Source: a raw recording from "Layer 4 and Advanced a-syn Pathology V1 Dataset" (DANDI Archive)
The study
Alpha-synuclein preformed fibrils, which seed Lewy-like aggregates, were injected into mouse primary visual cortex (V1), and neuronal calcium was imaged there in vivo to follow activity in layer 4 (3-6 months after injection) and at advanced pathology (11-13 months, other mice).

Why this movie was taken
It is one of many runs in the collection, not chosen for its content. Live Scnn1a-Cre:GCaMP8s mouse 1271, 6 months after injection; the file does not say whether it got fibrils or was a control. The run is labelled DG, read as drifting gratings; stimulus times are not stored. Two-photon GCaMP8s, mainly in layer 4 excitatory neurons, brightens when they fire and does not label aggregates. Left: fluorescence, fixed contrast. Right: same field, dF/F against each pixel's 30th percentile in this clip, black 0% to white +77%; fine speckle is noise, embossed edges are tissue motion. Recorded at 10 Hz, 4 raw frames averaged per movie frame (0.4 s); 150 frames, 0-59.6 s, an excerpt (raw frames 466-1065 of 1500). Averaging blurs fast events. Rigidly aligned, smoothed, downsized; bleaching not corrected. Scale not recorded; picture may be rotated or mirrored.

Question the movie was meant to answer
Which cells in this V1 field, if any, change their calcium signal during the visual stimulation run, when, and how alike in timing are they?

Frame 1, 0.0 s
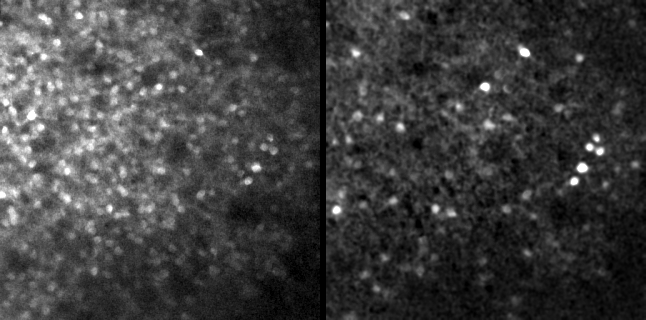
Layer 4 of primary visual cortex is already in an active state as this excerpt opens, with a few neurons firing strongly on top of it. These Scnn1a-Cre cells take direct input from the visual thalamus and pass it mainly to layer 2/3; in other work about nine in ten layer 4 cells of mouse V1 respond to gratings (PMC7092962), many prefer particular orientations or directions, and neighbours are often tuned differently. Spikes open voltage-gated calcium channels, and GCaMP8s brightens as it binds the calcium that enters, so each flash reports recent firing, here smeared over 0.4 s.

Small, round somata pack one side of the field densely and thin out toward the other, which probably reflects uneven expression, depth or optical access as much as cell number. Raw brightness mixes expression with activity, so the dF/F view is the better guide. There, a tight group of five neurons in the sparse region is strongly elevated together, along with a few scattered single cells, and perhaps two dozen others are weakly raised. The signal between somata is raised too, about 12% above baseline across the field, so neuropil is probably active and few cells sit at true rest.

The five may share a visual drive or local input, but one frame cannot show whether they started together. The run should probe which cells gratings recruit, and whether fibril-seeded pathology alters that; this mouse's treatment is unknown, and aggregates are invisible here.

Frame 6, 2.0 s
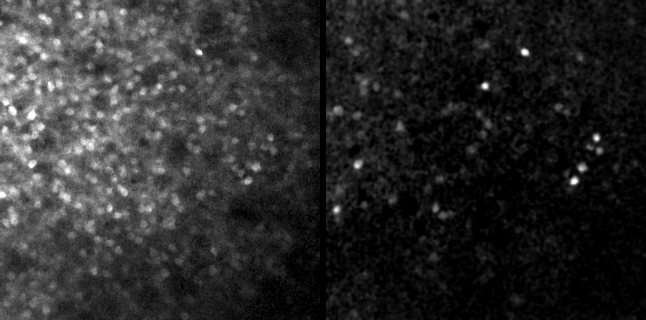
Activity across the layer 4 network is subsiding over these two seconds, but individual neurons wind down on their own schedules. In the group of five, one cell in the upper trio fades within the first second and another by 2.0 s; the third brightens by 0.8 s and stays high. Of the lower pair, one weakens while its neighbour holds. Shared elevation therefore did not mean shared timing, which weakens the idea of a single common drive and fits partly overlapping inputs or tuning.

Most weakly raised cells sink toward baseline, while one neuron on the dense side switches on at about 1.6 s and strengthens by 2.0 s. GCaMP8s decays within a few hundred milliseconds after brief firing, so cells still bright have probably kept firing.

The diffuse signal between somata also falls after 0.8 s, probably as neuropil activity ebbs with a stimulus ending or a change in arousal, though slight axial tissue movement could contribute.

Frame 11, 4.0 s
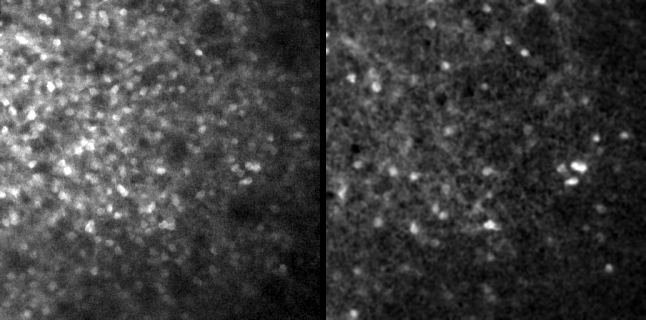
The layer 4 network turns over its active set, then many more cells join at the end. The dense-side neuron that had just switched on peaks at 2.4-2.8 s and fades by 3.6 s, while two strong single cells in the sparse region also decline. In the group of five, two of the upper trio sink to near baseline and the third dims until 3.2 s. In the lower pair, the upper member re-brightens at 2.8 s just as a previously silent cell touching it switches on sharply, while the lower member slowly weakens; by 3.6 s another neighbour outside the five has joined. Such staggered handover would fit a change in grating direction or phase recruiting differently tuned neighbours, though stimulus times are missing.

By 4.0 s some twenty or more scattered neurons have risen, together with the diffuse signal, which had flickered at 2.8 s and fallen back at 3.2 s. Probably a stimulus onset or arousal change drives somata and neuropil together. Slight tissue movement could add to the diffuse rise, but it would not readily explain strong signals in only selected cells.

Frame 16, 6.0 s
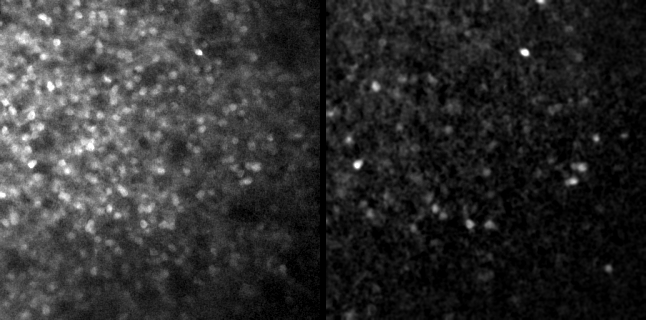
The broad recruitment of the layer 4 network proves brief: the diffuse signal is already lower at 4.4 s and mostly keeps sinking, while the recruited neurons fade one by one over the next 1-2 s. Many somata outlast the diffuse signal by longer than GCaMP8s decay after a short burst would explain, so their firing probably tapers. This fits a transient network-wide volley followed by more selective firing, but cannot separate a grating onset from arousal.

Some neurons follow their own course. One mid-field cell peaks at 4.8 s, as does an adjacent pair, whose members then decline at different rates. In the group of five, the last active cell of the upper trio and the lower member of the pair both fire again at 5.2 s, while the pair's upper member and the cell touching it fade steadily. A single cell in the sparse region re-intensifies from 5.2 s.

By 6.0 s the dense-side neuron that had peaked at 2.4-2.8 s fires strongly again, a nearby cell rises with it, and another cell brightens beside one that peaked at 4.4 s. Their rise without a diffuse increase favours selective drive over tissue motion.

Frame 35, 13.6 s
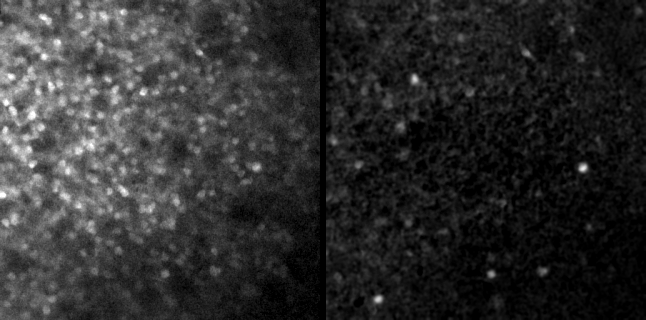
The layer 4 network keeps replacing one small active set with another. On the dense side, the two strongest cells overlap around 7 s, then part ways: one has fallen low by 8.4 s and fires again at 10.0 s, while the other fades, is low at 9.6 s and fires again at 11.2 s, alongside a neighbour that stays active through 13.6 s.

The group of five and its neighbours show the handover best. The upper trio is silent by 7.2 s and the lower member of the pair fades after 6.8 s. A close neighbour outside the original five peaks at 8.0 s and is down by 9.6 s; the pair's upper member, weak until then, fires again from 10.8 s and dominates from 11.6 s to the end. Such turn-taking argues further against a common drive and fits differing tuning, though intrinsic fluctuations remain possible.

The diffuse signal peaks again at 8.0 s with several scattered somata, then collapses by 9.2 s. This second brief volley, 4 s after the first, could mark repeated grating onsets, but two events cannot establish a rhythm. A weak rise follows at 10.0 s; after a quiet stretch from 11.2 to 12.8 s the signal returns at 13.2 s, to about 8%, late for a strict 4 s cycle.

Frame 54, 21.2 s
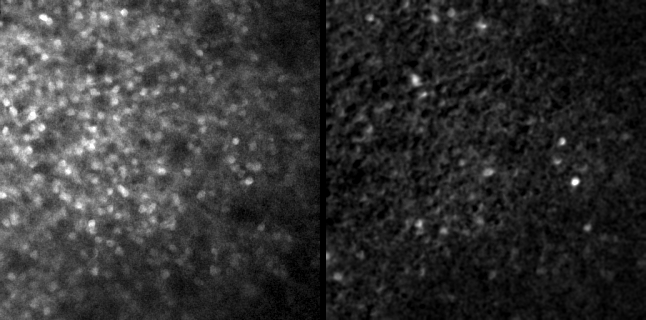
The layer 4 network swings between broad volleys and near-silence, and the volleys are beginning to look regular. At 14.8 s the diffuse signal has collapsed; it is up again by 16.0 s with many scattered somata, crests at 17.2 s at about 11%, is nearly gone by 18.8 s and returns at 20.8 s. Counting from the earlier crests at 0.8, 4.0, 8.0 and 13.2 s, the spacing averages 4 s, with one volley late. A repeated visual stimulus would pace the network this way; fluctuating arousal would usually be less regular, but cannot yet be dismissed.

In the group of five, the upper member of the lower pair hands over to the lower member, which is strong at 15.6-16.4 s, fades, and fires again at 20.8-21.2 s, in the next volley but one burst of its own per volley. A neighbour just outside the group starts alone at 19.2 s and peaks at 19.6-20.0 s. One dense-side neuron is high from 16.4 to 17.6 s, while the dense-side cell that fired at 2.4, 6.8 and 10.0 s fires again at 18.8 s, once more as the shared signal is at its lowest. Recurrence in the same cells suits repeated selective input.

The diffuse rise at 21.2 s is embossed and probably partly tissue motion; the compact bright somata are more trustworthy.

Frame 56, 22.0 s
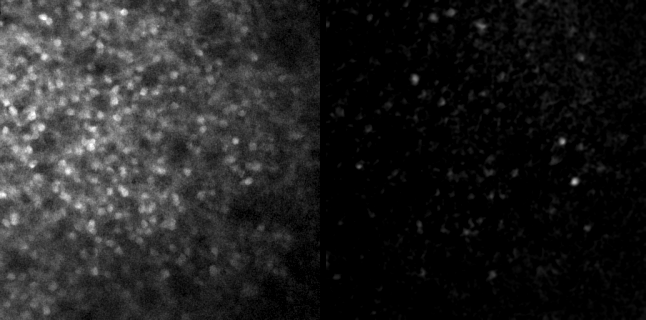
The layer 4 network drops back toward silence within 0.8 s, leaving a few neurons still active. The diffuse signal weakens by 21.6 s and falls to or below its clip baseline across the dense side by 22.0 s. Embossing disappears with it, so tissue settling back into place probably adds to an ebb in neuropil activity, and the two cannot be apportioned here.

Individual somata separate more cleanly. In the sparse region, the strong lower cell of the group of five and a second neuron nearby stay bright through 21.6 s and dim only modestly by 22.0 s, while a weaker cell between them almost disappears. Their persistence as the background collapses supports real firing, probably continuing or only just ending. The strongest dense-side cell fades gradually, its close neighbour is gone by 21.6 s, and a mid-field cell sinks to near baseline by 22.0 s. These unequal declines fit cells stopping at different times, though GCaMP8s decay also shapes the tails.

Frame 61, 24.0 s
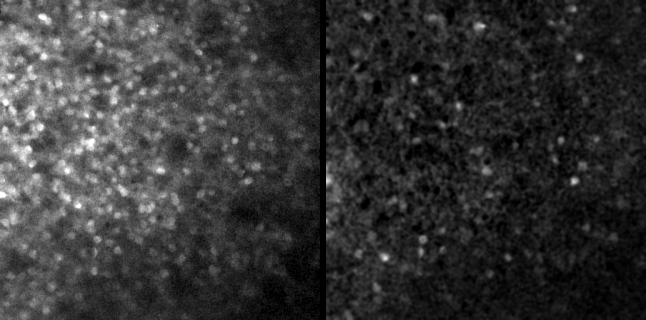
The layer 4 network passes through its quietest stretch so far, then is recruited broadly within about a second. At 22.4-22.8 s almost every neuron sits at or below baseline. The lower cell of the group of five and its nearby partner, the two that outlasted the previous ebb, dim slowly through 22.8 s; the lower cell then strengthens again by 23.6 s, so it probably resumes firing.

The diffuse signal returns faintly at 23.2 s, first toward one corner of the dense side, and covers most of the field by 24.0 s. Somata join unevenly: one cell at the edge of the dense region is up by 23.6 s, while another dense-side cell switches on sharply only at 24.0 s, along with a nearby pair. Many somata stay dark against the raised neuropil, as expected if this volley engages inputs and processes more widely than local spiking; in layer 2/3 of mouse V1, neuropil follows gratings more reliably than neighbouring somata do (PMC5519560).

The tissue moved sideways slightly during the lull but holds nearly still as the signal climbs, so lateral motion explains little of this rise; axial displacement cannot be excluded. The onset again falls about 4 s into the recurring pattern.

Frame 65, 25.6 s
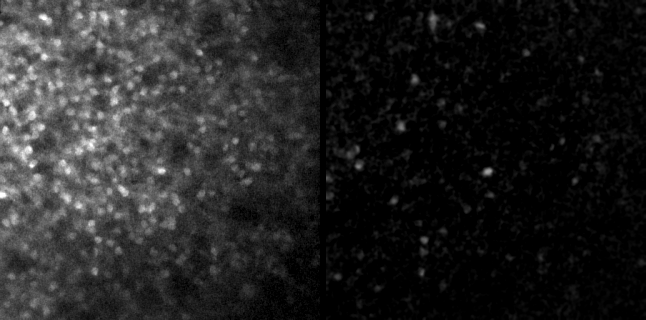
The layer 4 volley crests and collapses within about 1.6 s, and its neurons take part in sequence rather than together. The diffuse signal is highest at 24.4-24.8 s, falls by 25.2 s and is at or below baseline almost everywhere by 25.6 s, so neuropil activity probably ends quickly, with tissue settling perhaps adding to the drop.

The early participants leave first: the lower cell of the group of five, another sparse-region cell and the sharply lit dense-side cell are already fading at 24.4-24.8 s. Later recruits replace them. A mid-field neuron climbs to a peak at 24.8 s and is the brightest survivor at 25.6 s, while two dense-side cells appear at 24.4 s and decline at different rates. One more dense-side neuron emerges at 25.2 s and strengthens as the background collapses, which motion would not readily explain.

This order within one volley suggests that a shared drive, visual or arousal-related, sets the window while each cell's own inputs set its timing.

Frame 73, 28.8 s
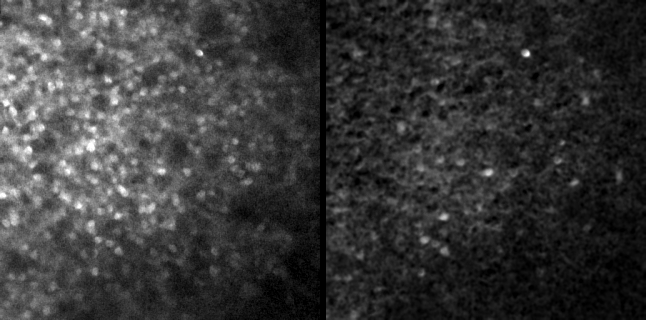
The layer 4 network falls almost silent, then is recruited again within about a second. As the last volley's survivors fade, one dense-side neuron fires late, peaking at 26.0 s and still faintly visible at 26.8 s. By 27.2-27.6 s nearly every cell and the neuropil are at or below baseline, a lull at least as deep as the one before the previous volley, probably from reduced drive, although weak firing would be hidden beneath this floor.

Selected somata lead the recovery: at 28.4 s a dense-side cell, the mid-field cell and a few others are up while the diffuse signal is still faint. By 28.8 s that signal covers much of the field, the mid-field cell is strong again and a sparse-region neuron has switched on sharply. The mid-field cell thus joins two successive volleys about 4 s apart, as a repeated stimulus could produce, but fluctuating arousal remains possible. Embossing at 28.8 s makes the diffuse rise less secure than these compact somata.

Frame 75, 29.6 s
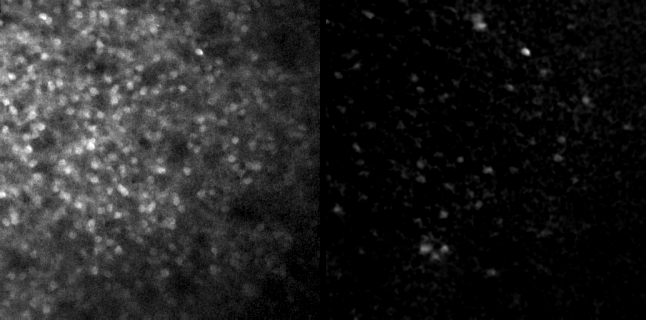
The layer 4 volley ends within 0.8 s, again leaving a small, selective set of neurons active. The diffuse signal is already weaker at 29.2 s and at or below baseline over most of the field by 29.6 s. At 29.2 s, though, a dozen or more round mid-field and dense-side somata stand out, so the volley did recruit cell bodies and was not only tissue movement. The mid-field cell has passed its peak, and most of its companions fade with it by 29.6 s, faster than after the first volley, which suggests brief firing.

The sharply lit sparse-region neuron holds on as the rest collapse, so it probably keeps firing. A pair at the edge of the dense region starts faintly at 29.2 s and strengthens by 29.6 s, late recruits like those of the previous volley. A small cluster below the dense region also brightens, but its blurred, shifted outline could partly reflect a change in focus as tissue resettles.

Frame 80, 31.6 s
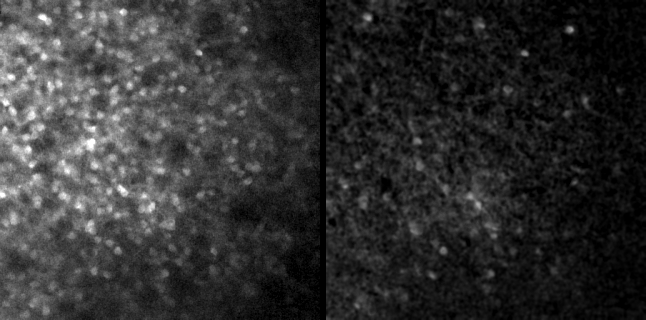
The layer 4 network idles for about a second, then is recruited into another broad volley. During the lull, the sharply lit sparse-region neuron loses about half of its signal by 30.4 s, the cluster below the dense region fades in place by 30.4 s, and the edge pair lingers, so at least one member probably keeps firing.

Individual cells fire before the volley. The dense-side neuron that flashes at 30.4 s is the one that fired at 6.8, 10.0, 18.8 and 26.0 s, again while the shared signal is down, so it prefers the opposite phase of the cycle. A weaker, longer-lasting companion joins it, and a cell below the dense region peaks at 30.8 s, already fading as the diffuse signal spreads at 31.2 s. Membership then shifts within 0.4 s: a dense-side soma and two sparse-region cells drop back by 31.6 s, while another sparse-region neuron strengthens and a pair at the lower dense edge brightens with surrounding neuropil.

Embossing is mild, favouring neural recruitment, though axial motion may contribute. The rise begins a little under 3 s after the last, early but still building at 31.6 s, so it does not overturn the recurrence near 4 s.

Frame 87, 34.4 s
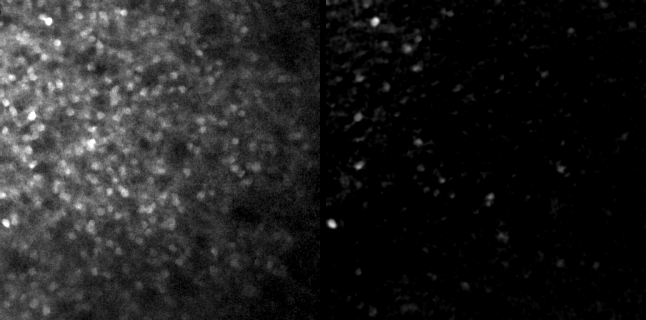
The layer 4 network sustains this volley for over 2 s, builds it to a sharp crest at 33.2 s, and ends it within about a second. The diffuse signal hovers near 5-6% from 31.6 to 32.8 s, then doubles to about 12%, among the highest levels since the opening seconds, with more bright somata than at any time so far bar the first second; it is back down at 33.6 s and at or below baseline over most of the field by 34.4 s. The shared drive probably peaks and stops quickly, although tissue shifts at the crest could inflate it.

Each neuron keeps its own window within that period. A sparse-region neuron switches on at 32.0 s and stays strong through 33.6 s. One dense-side cell climbs from 32.0 s to a plateau around 32.8-33.6 s, another peaks at 33.2-33.6 s, and a neuron at the dense corner rises from 32.8 s and is still bright at 34.4 s. A neuron at the field's edge is the brightest of all by 34.0 s; its clipped outline at 32.8 s means lateral shift may have helped expose it.

The dense-side neuron that has fired in earlier lulls rises at 34.0-34.4 s as neuropil collapses, once more out of step with the rest. Such staggered, compact signals favour cell-specific input within a shared drive.

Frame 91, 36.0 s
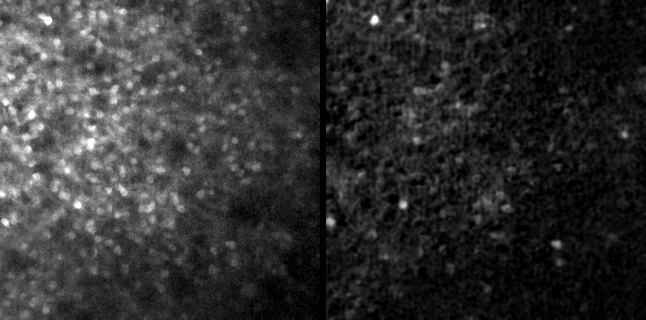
The layer 4 network falls silent for under a second, then enters another volley that again starts in selected cells. At 34.8-35.2 s the last volley's late recruits dim at different rates and neuropil stays at or below baseline. The neuron at the field's edge remains bright through 35.6 s, well after tissue has settled, so its signal was probably real firing rather than exposure by lateral shift.

A few somata at the lower dense edge brighten at 35.2 s, before the diffuse signal returns at 35.6 s and spreads by 36.0 s. Membership then changes sharply: a dense-side neuron switches on at 36.0 s, a cell near the dense corner re-fires after fading, and two sparse-region neurons, faint at 35.6 s, strengthen. Many somata remain dark against the raised neuropil, consistent with broad input but selective spiking. Embossing at 36.0 s makes the size of the diffuse rise less secure, but its timing, about 4 s after the last onset, keeps to the recurring pattern and so fits a paced stimulus better than drifting arousal.

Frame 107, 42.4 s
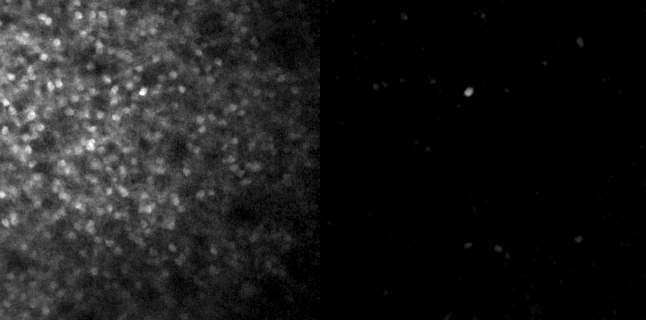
The layer 4 network passes through the end of one volley, a short trough and a more selective second wave before falling nearly silent. At 37.2 s the diffuse signal is still high with little embossing, while scattered somata have replaced the dense-side neuron that switched on at 36.0 s. This strengthens the case for real recruitment. The volley ebbs by 37.6-38.0 s, flickers at 38.4 s with a tissue shift, and is down at 38.8 s; the dense-corner neuron fires strongly through 38.0 s, then weakens.

The second wave starts at 39.6 s, on the 4 s pattern: the diffuse signal returns modestly, and a neuron at the lower dense edge and one at its mid-field side are already bright, peaking at 40.0 s, while one below the dense region peaks at 40.0-40.4 s. At 40.8 s a neuron that was dark 0.4 s earlier becomes the brightest in the field, as several dense-side somata join. The diffuse signal crests at 41.2 s, at only about 6%, while the first recruits weaken and a cell near the bright neuron strengthens. By 42.4 s only the bright neuron remains clear, so its firing probably continued or ended recently. Its rise without strong embossing favours cell-specific input over motion.

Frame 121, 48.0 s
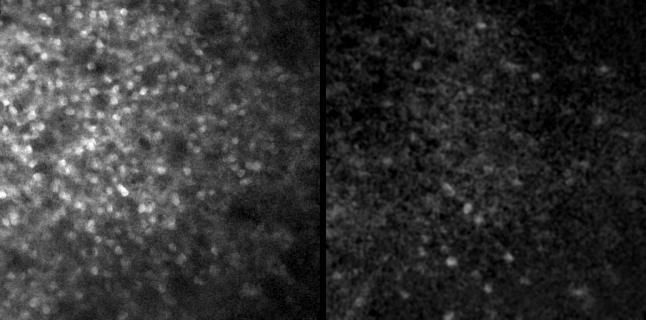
The layer 4 network stays quiet for about 2 s, then enters two broad but modest volleys a little over 3 s apart, while one neuron follows a much longer course. That neuron, which had switched on at 40.8 s, loses well over half its signal by 44.0 s, brightens again with the first volley to a second peak at 45.6 s, and is lost in the background by 48.0 s. A single burst decaying in GCaMP8s cannot explain that second peak, so it probably fired in at least two bouts, with sparse firing between them holding its signal above the silent field.

The diffuse signal returns faintly below the dense region at 44.4 s, covers much of the field by 44.8-45.2 s, thins by 46.0 s and is gone by 47.2 s. A pair below the dense region stands out late, at 46.0 s; one member dims, then brightens again at 48.0 s as the second volley recruits several lower-dense-edge somata. A lateral shift present from the lull through the first volley could distort that rise, but the second, to about 7%, comes with the tissue nearly still, so shared neural drive explains it better. Both fall in the windows expected from a 4 s cycle.

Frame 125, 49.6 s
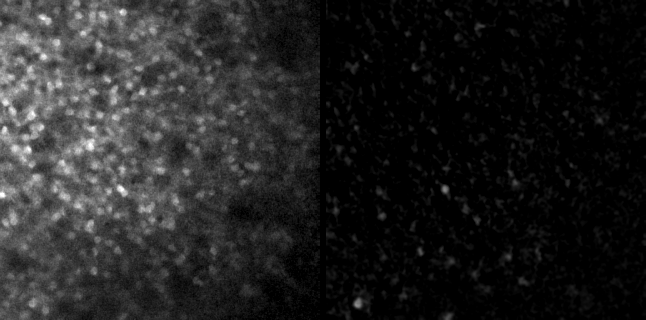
The layer 4 network ends this volley within about 1.6 s, and two neurons outlast the rest. The diffuse signal holds through 48.4 s, thins by 48.8-49.2 s and is at or below baseline almost everywhere by 49.6 s, so the shared drive is probably withdrawn, with tissue settling perhaps adding to the fall.

At the lower dense edge, two neighbouring somata already active at 48.0 s fade after 48.4 s. A cell close to them, weak at first, instead strengthens to a peak near 49.2 s and remains clear at 49.6 s. Its rise against falling neuropil favours its own input or excitability over motion, repeating the late-recruit pattern. Another neuron, well below the dense region, switches on sharply at 48.4 s and dims slowly, probably with some continued firing. A sparse-region cell also peaks at 48.4 s but fades faster. The brief dense-side cluster at 48.4 s is less secure, because its crescent-shaped outlines suggest displacement.

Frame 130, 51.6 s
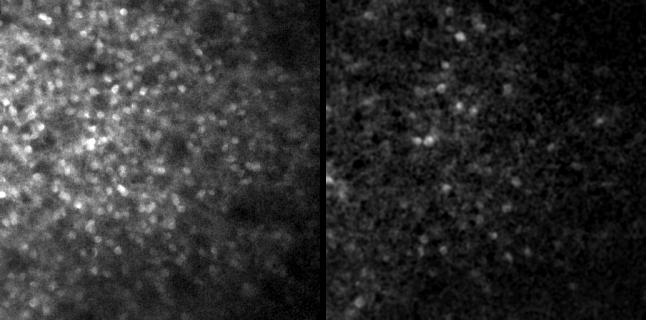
The layer 4 network makes two quick attempts at recruitment separated by a near-silent dip. The late recruit at the lower dense edge fades by 50.0 s, when a neuron just below it flashes against quiet neuropil and lasts through 50.4 s. By then the diffuse signal covers much of the field, with several dense-side somata. It collapses at 50.8 s and returns by 51.2 s; a fall and rebound this fast could come from brief neural synchrony, but axial tissue movement probably contributes.

Individual neurons bridge that dip more convincingly. A mid-field cell starts at 50.4 s, is brightest at 50.8 s and then fades. On the dense side, one neuron declines as its close neighbour emerges at 50.8 s, as do a nearby pair; all three are strong at 51.2 s. Another adjacent pair joins at 51.2 s, with its second member clearer at 51.6 s. Local inputs therefore seem to be drawing in cells before the broad signal recovers, repeating the somata-first pattern.

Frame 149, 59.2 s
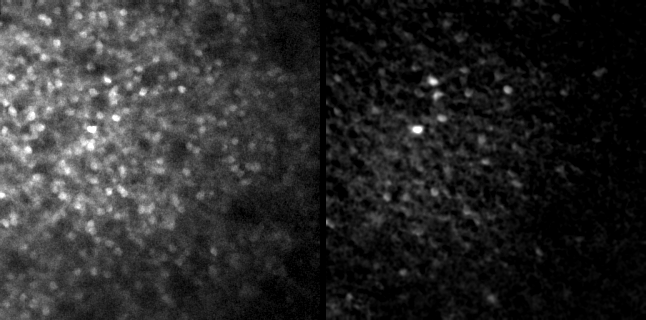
The layer 4 network builds its volley to a crest at 53.2 s, carries it through 54.0 s, loses it by 54.8 s, then re-engages fully from 55.6 to 57.2 s and only weakly around 59.2 s, with different neurons dominating. Of the adjacent pair lit earlier, one dense-side member persists through 54.0 s. Another dense-side cell is strong by 52.4 s and a touching neighbour joins at 53.2 s. As these fade, the neuron just above the pair, weak at 55.2 s, becomes the brightest in the field at 55.6 s and stays strong to 59.2 s, too long for decay after one short burst, so it probably keeps firing.

A second dense-side cell and a mid-field cell are also recruited at 55.6 s, decline after 56.8 s to a low near 58.4 s, and brighten again at 59.2 s, which suggests shared drive, although the diffuse signal and embossing change with them. A close neighbour instead peaks at 57.2 s and fades slowly, and a cell at the dense edge, on since 55.2 s, simply fades. The crests at 53.2 and 56.8 s lie close to 4 s apart, as earlier ones did, while individual membership differs each time: a recurring drive sets the windows, and each cell's inputs set its participation.

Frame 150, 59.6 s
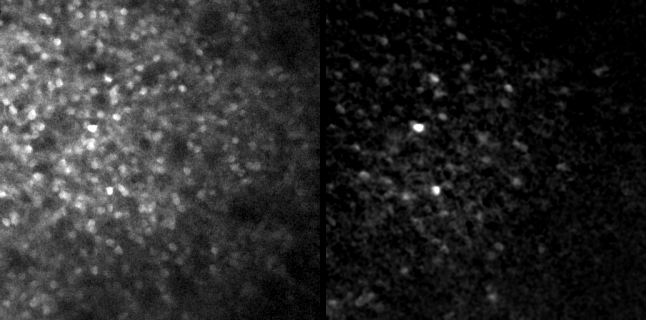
The layer 4 network's weak last re-engagement holds at a low level as the excerpt ends, while individual neurons go separate ways within 0.4 s. One neuron near the lower part of the dense region, only faintly raised at 59.2 s, brightens to rival the strongest cell in the field, so it probably fired a burst in this interval. A nearby cell rises much less, and a few others stay weak.

The long-active dense-side neuron remains the brightest, extending its run since about 55.6 s. Meanwhile the two cells above it, a smaller one beside it and the mid-field cell all dim, and the diffuse signal stays near 2-3%. The tissue shifts a little, but displacement would hardly brighten one compact soma this much while its neighbours fade.

This burst favours cell-specific input or excitability. It also falls where the 4 s pattern would place the start of the next volley, so it may be an early participant rather than a late one. The excerpt stops before its decay, so how long it fires is unknown.

